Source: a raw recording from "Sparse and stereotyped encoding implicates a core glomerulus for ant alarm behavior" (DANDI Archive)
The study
The authors image odour-evoked calcium signals in the antennal lobe, the brain's first smell centre, of living clonal raider ants (Ooceraea biroi). They ask how alarm pheromones are represented across its glomeruli and how alike this is between individuals. General odorants and a paraffin oil control were also tested.

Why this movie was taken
It is one of many recordings, from the general odorant set. A 60-day-old transgenic worker expresses GCaMP6s in olfactory sensory neurons, whose axons end in the glomeruli; brightness rises with calcium. The right antennal lobe was imaged by two-photon microscopy; up is lateral, right is anterior (the picture may be rotated or mirrored). 48% ethylpyrazine was given from 2.3 to 7.3 s. Left panel: fluorescence, dim planes brightened. Right panel: rise over the first two volumes, black 0% or less to white +236%; falls are not shown, and movement or depth drift can cause speckle, patches or bright edges. Each frame is a maximum projection of 8 of 33 planes (35-140 µm deep, 15 µm apart), so depth is lost. Sideways shifts were cancelled plane by plane; bleaching was not corrected. There are 40 frames, about 1.2 s apart, over 0-47.18 s; pixels are 0.385 µm.

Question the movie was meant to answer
Does calcium in the antennal lobe change around ethylpyrazine delivery, and if so where, when and for how long?

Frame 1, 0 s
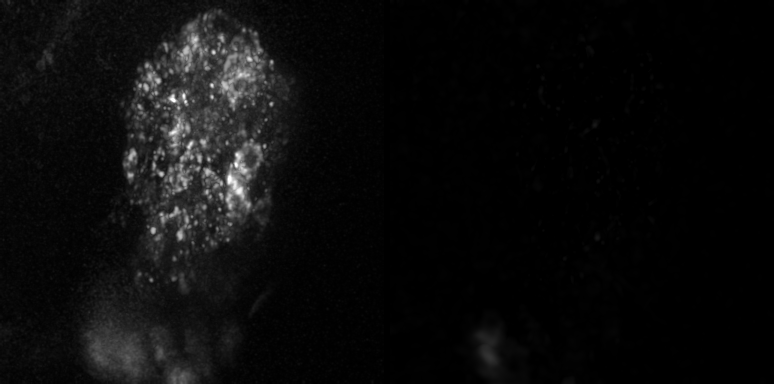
The axon terminals of olfactory sensory neurons fill this antennal lobe, the ant's first smell centre. Each neuron's cell body sits in the antenna. From other insects, neurons sharing a receptor are known to converge on the same glomerulus, where they synapse onto projection neurons and local interneurons. Clonal raider ants have roughly 500 glomeruli, so an odour can be encoded by which small subset becomes active. When odorant opens receptor channels, spikes reach the terminals, calcium enters through voltage-gated channels and GCaMP6s brightens; this slow sensor outlasts the spikes, so its decay will overstate how long firing lasts. Ethylpyrazine will test which glomeruli its receptors feed.

The lobe is now at rest, 2.3 s before odour. Resting fluorescence outlines a dense, granular neuropil, probably axon bundles and terminals, with brighter clusters on the anterior side that may reflect more sensor or higher resting calcium rather than a response. The lobe shows almost no rise, as expected because this volume helps define the baseline. A faint rise appears only in the diffuse tissue beyond the lobe's medial end; it precedes the odour, so it is not evoked by it, and is probably movement or spontaneous fluctuation.

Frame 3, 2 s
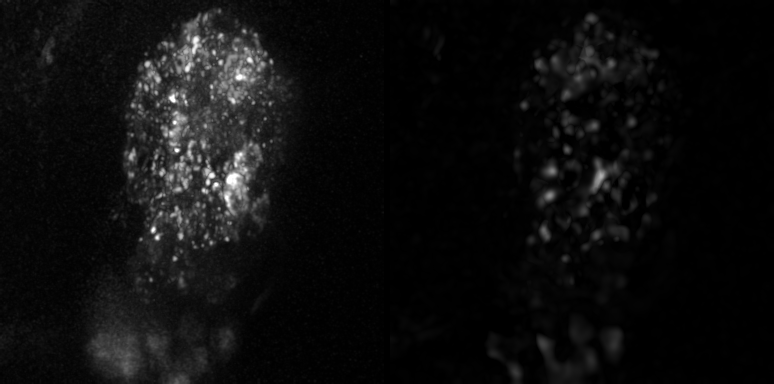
The antennal lobe changes abruptly just as ethylpyrazine delivery begins, but much of this change is probably the brain moving rather than its sensory axons firing. After two quiet volumes, rises appear at once as scattered spots throughout the lobe, and also in the diffuse tissue beyond its medial end. The resting texture is rearranged too: the ring-like outline in the anterior cluster gives way to a solid bright patch, and a bright posterior-edge profile fades. That is what a shift in depth, bringing different axon terminals into the planes, would produce; the ant may have flinched or pulled on its brain.

Real calcium entry could still be mixed in. The strongest candidates are the anterior cluster, which also brightens in raw fluorescence, and two compact patches near the posterior side. Odour-driven glomeruli should hold their place and shape while the odour lasts, then decline; a displaced brain would leave a fixed speckle or snap back.

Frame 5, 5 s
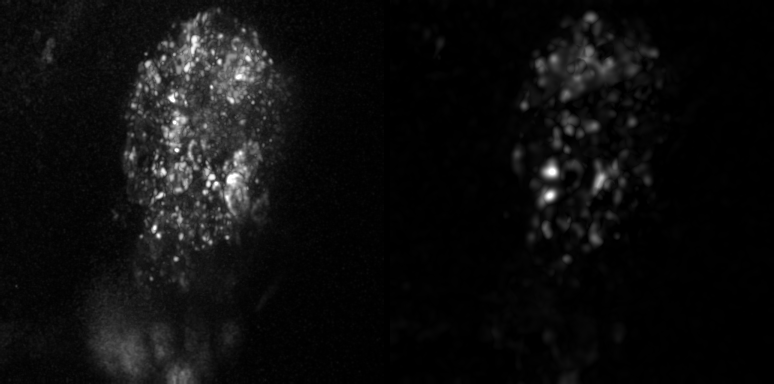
Two small sites near the lobe's posterior side stand out while ethylpyrazine flows, but they are not alone in climbing. Their signal rises from volume to volume, centres approaching the top of the display range (+236%), and both keep their place and compact outline. Sustained firing of sensory neurons could keep admitting calcium to these terminals while odour build-up and the slow sensor stretch the climb. Each is only about 4 to 5 µm across, so they may be parts of one glomerulus, or axon bundles, rather than two whole glomeruli.

Most scattered spots strengthen too, typically by about 40% since 2 s, as does the lateral haze, while the resting texture drifts steadily away from its pre-odour pattern. A brain sliding gradually through the imaged planes would do this, although weak, broad activation cannot be excluded. In this ant's paraffin oil trial, a brain shift produces similar spots, haze and anterior band, but no such bright posterior pair. The pair is therefore the best candidate, not yet a proven response. The anterior cluster strengthens only slightly, and the rise beyond the medial end has largely faded, so it does not track the odour.

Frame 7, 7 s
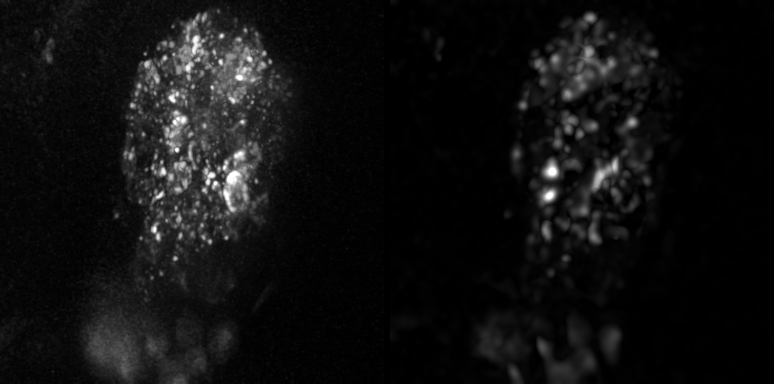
The two small posterior sites have reached a plateau as ethylpyrazine delivery ends. Their centres stay near the top of the display range, so a small further climb could be hidden there, but their outlines have also stopped growing much. Receptor drive could be keeping calcium entry matched to its removal. Yet the scattered spots elsewhere in the lobe also kept strengthening to 7 s, to about twice their level at 2 s, so the pair's time course does not by itself separate odour from a brain still sliding in depth.

The brain is apparently moving again. The diffuse tissue beyond the medial end brightens, mostly by 7 s, and its soft profiles rearrange in raw fluorescence. The anterior cluster regains its ring-like outline, while its rise stretches into a band with curved, edge-like neighbours. These changes fit a tilt or depth shift better than newly recruited glomeruli, although some activation in the anterior cluster cannot be excluded. The posterior pair keeps its place and shape through this disturbance, so this particular shift does not create it. The lateral haze strengthens but breaks up into speckle, leaving its origin unresolved.

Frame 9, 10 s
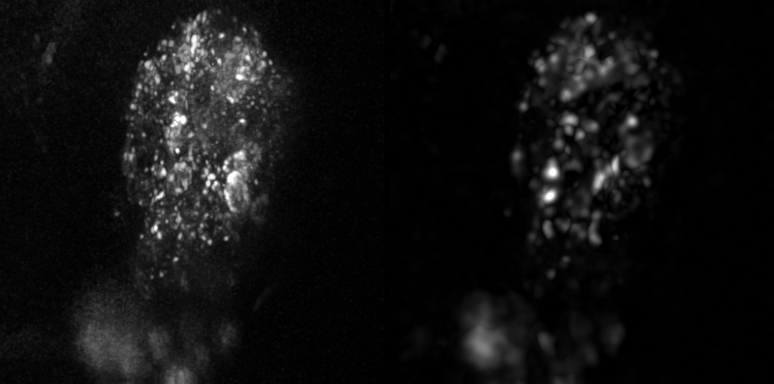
The two small posterior sites begin to part company in the seconds after ethylpyrazine ends. The lateral site's bright core shrinks and its raw fluorescence slips slightly by 10 s, while the medial site's outline widens a little; both remain near the top of the display range. Its sensory neurons may be starting to fire less as odour clears, while odour lingering around the antenna and slow calcium clearance sustain the rest. But terminals drifting out of the imaged planes at one site and into them at the other would look the same, and this persistence does not show sustained spiking.

The rest of the lobe gives no clear off-response. Many scattered spots persist, while the curved, edge-like rises beside the anterior cluster weaken, supporting movement as their origin. A rounded patch lateral to that cluster emerges mainly by 10 s, and could be late activation or a depth shift. Beyond the medial end, the soft anterior profiles dim and partly return as a broad posterior one brightens; this shifting pattern, in step with raw fluorescence, still suggests displaced tissue.

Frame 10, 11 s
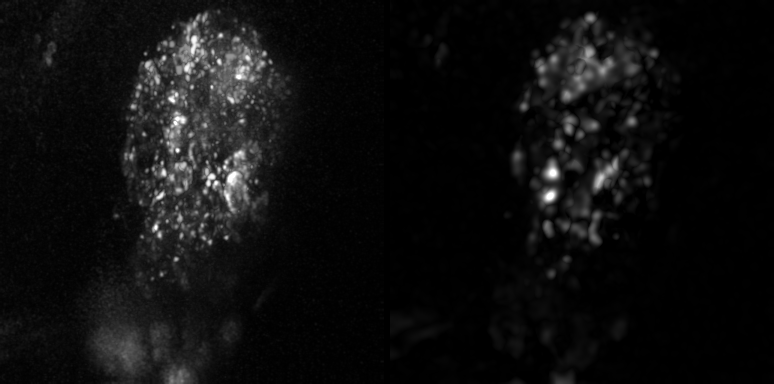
The posterior pair of small sites still holds its signal about 4 s after ethylpyrazine ends, with cores near the top of the display range and little change in outline from 10 s. In other neurons GCaMP6s typically loses half its signal within a second or two, so sensor decay alone is becoming a poor explanation. Lingering odour or continued firing of the sensory neurons could be keeping calcium high. A lasting depth shift could equally hold a site bright, as it may for the persistent scattered spots, and because those spots also climbed during odour, the pair's climb does not rule this out.

The brain apparently shifts again. The broad rise beyond the medial end collapses within one volume as its raw profile dims and moves. The rounded patch lateral to the anterior cluster fades sharply at the same time, so my suggestion of late activation there now looks unlikely.

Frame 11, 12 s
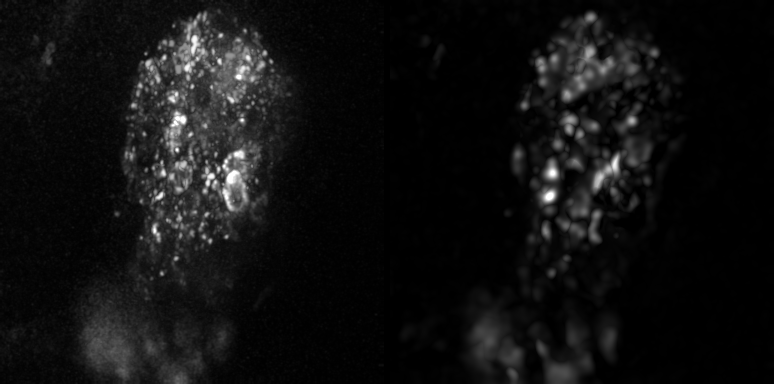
The brain appears to have moved back toward the position it held a few seconds ago, while the posterior pair of small sites keeps its signal almost 5 s after ethylpyrazine ends. Within one volume, the anterior cluster regains its ring-like outline, the narrow rises along its edge sharpen, the rounded patch lateral to it returns, and the diffuse tissue beyond the medial end rises again as its raw profiles rearrange. Separate regions switching off and on together is hard to explain by odour-driven sensory terminals, and fits repeated tilting or depth shifts, perhaps from the ant's own movements.

The pair stays in place and bright in both brain positions, so its signal does not depend on this latest shift. The more lateral site's core is smaller and the medial one is not, which could be calcium starting to decline in one set of terminals or a slow drift that moves them out of the planes. Lingering odour, prolonged firing and a lasting displacement all remain possible reasons for the persistence.

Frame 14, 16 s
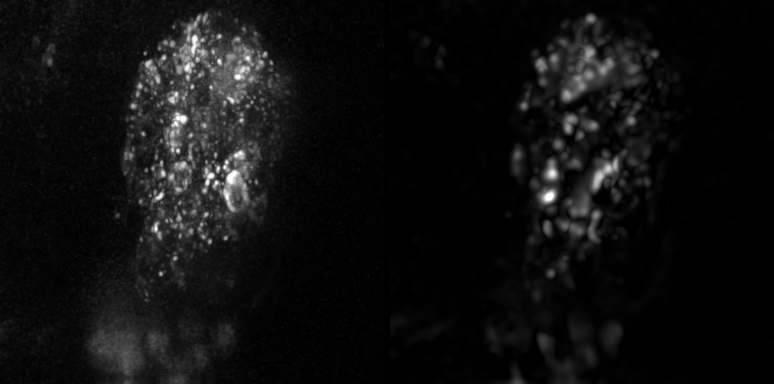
Signal falls in the more lateral of the two posterior sites about 6 to 9 s after ethylpyrazine ends, while its medial neighbour strengthens slightly. The lateral core shrinks and dims, and the medial outline widens, so the medial site is not hiding a comparable decline behind the display limit. The brain still seems to rock between two positions, as the diffuse tissue beyond the medial end fades, returns and fades again. The lateral site is dimmer even between moments when that tissue looks alike, so its decline does not come from this rocking.

Its sensory neurons may be firing less as lingering odour clears or their receptors adapt, letting terminals remove calcium; the two sites could then belong to separate glomeruli with different sensitivities. Opposite changes a few micrometres apart also fit a slow drift that moves one site's terminals out of the sampled planes and brings in more of the other's. Most scattered spots and the band at the anterior cluster persist without a matching decay, still more like displaced tissue than an odour response.

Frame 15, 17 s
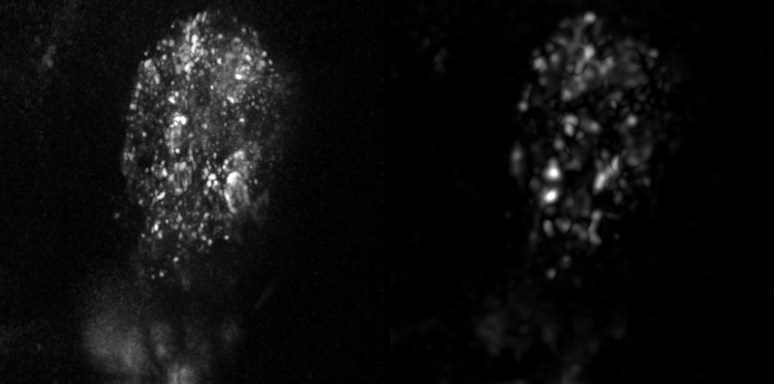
The more lateral posterior site regains part of its signal within one volume, almost 10 s after ethylpyrazine ends, so the fall seen at 16 s was not simply calcium clearing. Its bright core widens again while its medial neighbour narrows slightly, the reverse of the preceding seconds. The lateral site is still weaker than at 7 s.

The brain has apparently shifted again: the anterior cluster's ring-like outline turns into a brighter cap, the soft profiles beyond the medial end rearrange, and their rises fade. The same shift could bring more of the lateral site's axon terminals back into the sampled planes. Renewed firing of its sensory neurons, perhaps from lingering odour, is possible but less likely, since no other compact site brightens comparably.

The lateral haze and the diffuse rise beside the anterior cluster both dim in this interval, which fits displacement better than simultaneous calcium clearance. Movement therefore sets at least part of the pair's brightness.

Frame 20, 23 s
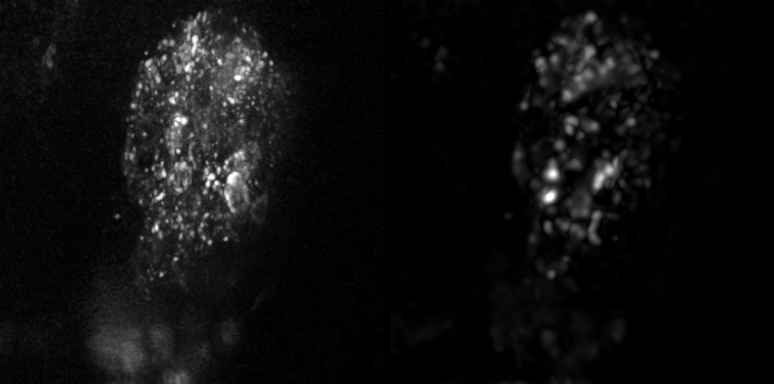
The posterior pair of small sites stays elevated nearly 16 s after ethylpyrazine ends, far longer than GCaMP6s decay alone should allow. The lateral core dips sharply at 21 s, as the medial outline widens, and then partly recovers. It remains clearly smaller than at 7 s, whereas the medial site has not declined. Odour at 48% could linger on the antenna and keep some sensory neurons firing, more at one site than the other. The missing return toward baseline also makes a lasting depth shift plausible, since the scattered spots and the anterior band persist in the same way, and the brief see-saw between the sites looks mechanical.

The brain apparently keeps rocking. The tissue beyond the medial end brightens to a peak at 19 s and fades by 23 s, while a diffuse patch beside the anterior cluster brightens at 21 s and then partly dims. Neither resembles a newly recruited glomerulus.

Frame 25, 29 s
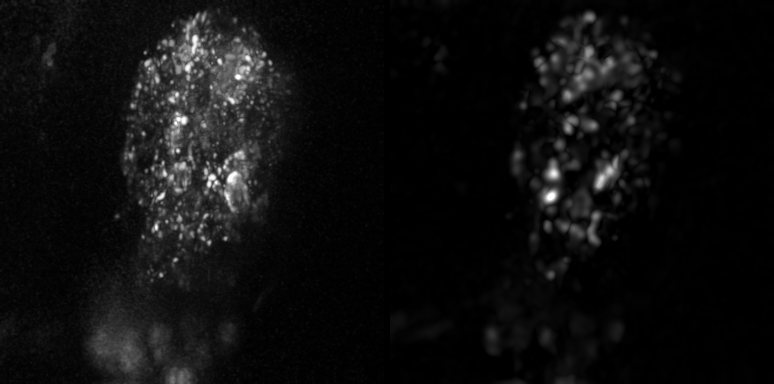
The posterior pair of small sites holds its signal almost unchanged to nearly 22 s after ethylpyrazine ends; the lateral core is at most slightly dimmer, within its recent fluctuations. If this is calcium, the sensory neurons must still be firing, perhaps on odour clinging to the antenna. Yet the scattered spots and the anterior band stay just as high. The longer all of them persist together, the more likely it is that a lasting depth shift supplies much of the pair's level.

The tissue beyond the medial end brightens at 24 s, nearly fades by 25 s, rises again at 27 s and drops by 28 s. GCaMP6s usually decays too slowly to lose most of its signal within one volume, so repeated brain movement remains the better explanation. At 27 s several lobe spots step up in the same volume, including one medial to the lateral haze's anterior end that then stays brighter. A shared step about 20 s after odour fits a small displacement better than a newly recruited glomerulus. The posterior pair does not follow the medial tissue's swings, so they are not what keeps it bright.

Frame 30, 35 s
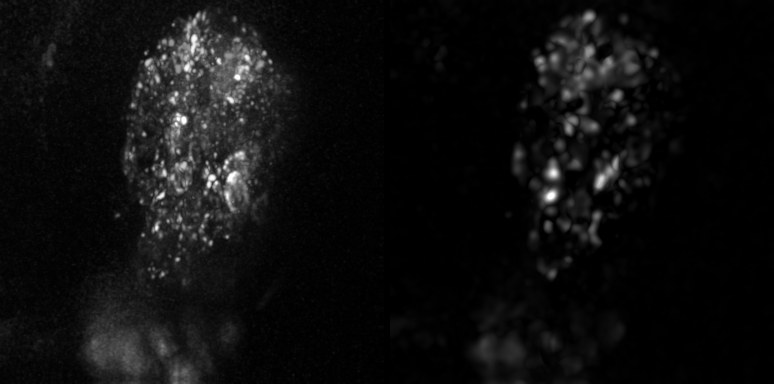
The posterior pair of small sites keeps its signal to almost 28 s after ethylpyrazine ends, with small flickers in the cores and little net decline. The scattered spots and the anterior band are about as steady. This plateau says little new about odour clearance: terminals whose sensory neurons had stopped firing should have dimmed long ago, so either firing continues or a lasting depth shift holds part of the signal up.

The tissue beyond the medial end still swings, brightening at 31 s, almost vanishing at 33 s, then returning at 34 s in a pattern that is rearranged by 35 s. A narrow rise at the edge of the anterior cluster and the rounded patch lateral to it brighten, fade and return with it, although the rest of the lobe's texture changes little. The same movement therefore reaches the anterior side of the lobe as well as the tissue beyond it, perhaps driven by muscle, gut or haemolymph. The posterior pair does not share these swings.

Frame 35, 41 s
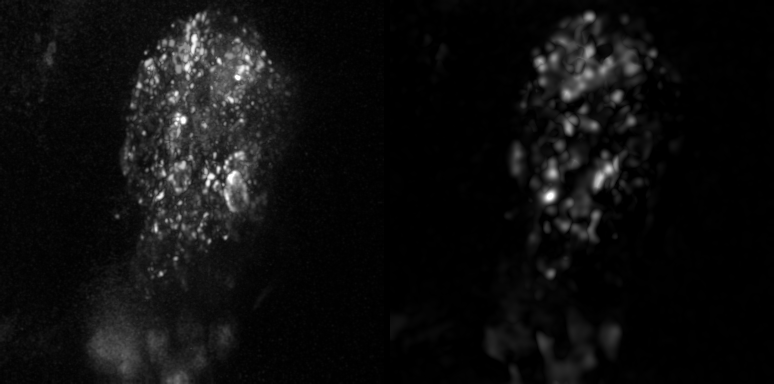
Signal in the more lateral of the two posterior sites falls clearly, while its medial neighbour stays near the top of the display range, about 29 to 34 s after ethylpyrazine ends. Most of the drop comes in one step between 39 and 40 s. In that same volume the lateral haze, the spots along its medial edge and part of the anterior band brighten. The tissue beyond the medial end rises at 38 s, fades and returns at 41 s, so the decline does not follow its swings.

Falling calcium, as the sensory neurons finally fire less, is one explanation. But a sudden loss here with simultaneous gains elsewhere fits better with the lobe slipping in depth and carrying some of the site's terminals out of the sampled planes; the ring-like anterior outline also becomes more complete. The lateral site recovered from an earlier dip, so this fall does not establish clearance. The medial site's persistence shows that the two are not one uniformly changing glomerulus.

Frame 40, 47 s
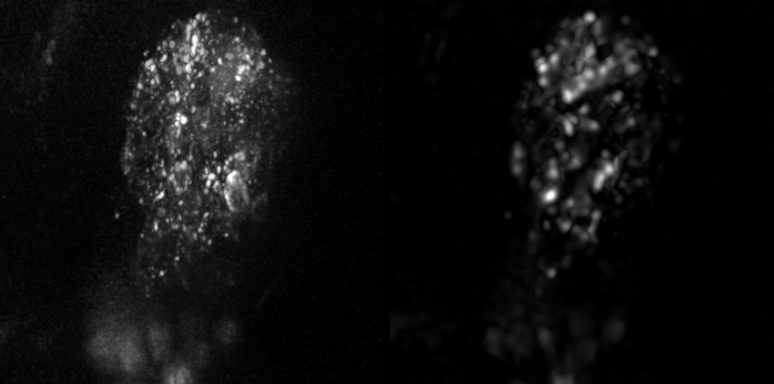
The medial posterior site still holds its signal as the recording ends, almost 40 s after ethylpyrazine, while its lateral neighbour has faded a little further since 41 s. The lateral site's raw fluorescence is now close to its resting level, although a smaller rise remains. Sensory terminals clearing their calcium could end this way, but the rise along the medial edge of the lateral haze has strengthened again, so slow depth drift probably still contributes. The tissue beyond the medial end keeps rearranging from volume to volume without disturbing the medial site.

Overall, this movie does not establish an odour response. Most rises resemble those produced by a brain shift in the same ant's paraffin oil trial. The two posterior sites are the best candidates, because that trial lacks them, but they are smaller than a typical responding glomerulus, climb along with the rest of the lobe, and behave differently afterwards. Single-plane tracking across repeated trials would help decide.

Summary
Each antennal sensory neuron sends its axon to the antennal lobe, where, in other insects, neurons sharing a receptor converge on one glomerulus. Spikes admit calcium to the terminals and GCaMP6s brightens, so an odour should appear as a few active glomeruli. The lobe was quiet for two volumes. At about 2.4 s, as ethylpyrazine began, rises appeared across it while its resting texture rearranged, so the brain probably moved. Two small posterior sites, each 4 to 5 µm across, then climbed through delivery and levelled off by 7 s; most scattered spots climbed too, roughly doubling. Afterwards the sites diverged. The lateral one weakened from about 8 s, dipped at 16 s, partly recovered at 17 s, dropped in a step between 39 and 40 s and ended low; the medial one stayed high to 47 s. Scattered spots and the anterior band persisted, as a lasting depth shift would leave them. Tissue beyond the medial end and the lobe's anterior edge brightened and dimmed together repeatedly, probably by moving.

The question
The movie does not settle it. Fluorescence changes around delivery, but most of the change is probably displacement. The same ant's paraffin oil trial shows a similar set of spots, lateral haze and anterior band, appearing by about 6 s and vanishing within one volume at 29 s. The two posterior sites are absent there, so they remain the best candidates for calcium; they brighten from about 2.4 s and plateau by 7 s. Against them, they are small, the whole lobe climbs alongside, and neighbouring texture rearranges. In a repeat ethylpyrazine trial of this ant, a ring-like glomerulus about 13 µm across in the anterior lateral lobe rises to nearly +500% and stays high for tens of seconds; roughly the same place hardly changes here. In another ant a response also lasts to the end of the recording, so a lasting signal is not in itself unusual for this odour. Duration here is unresolved. Related work on this ant left out trials with evident motion artefacts (PMC11265976).

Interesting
1. The two posterior sites diverge: by 47 s the lateral one is clearly dimmer and the medial one is not. They could be terminals with different receptor sensitivity or adaptation. Confidence is low, because they sometimes change in opposite directions and the last drop coincides with gains elsewhere, as drift would cause. Motion-corrected single planes with a calcium-independent reference dye would test this.

2. The lobe's texture shifts within one volume of odour onset and keeps drifting during delivery. Displacement is very likely. The ant's similar shift during paraffin oil shows that ethylpyrazine is not needed; airflow or spontaneous movement could be the cause. Filming antennae and mouthparts during odour, paraffin oil and blank trials would help.

3. The soft profiles beyond the medial end brighten and dim in step with rises at the anterior edge of the lobe, while the posterior pair does not follow. Muscle, gut or haemolymph movement could tilt the brain so that some parts shift more than others. Shared motion is likely, its driver a guess. Faster imaging with anatomical staining in ants expressing a calcium-independent label would test it.

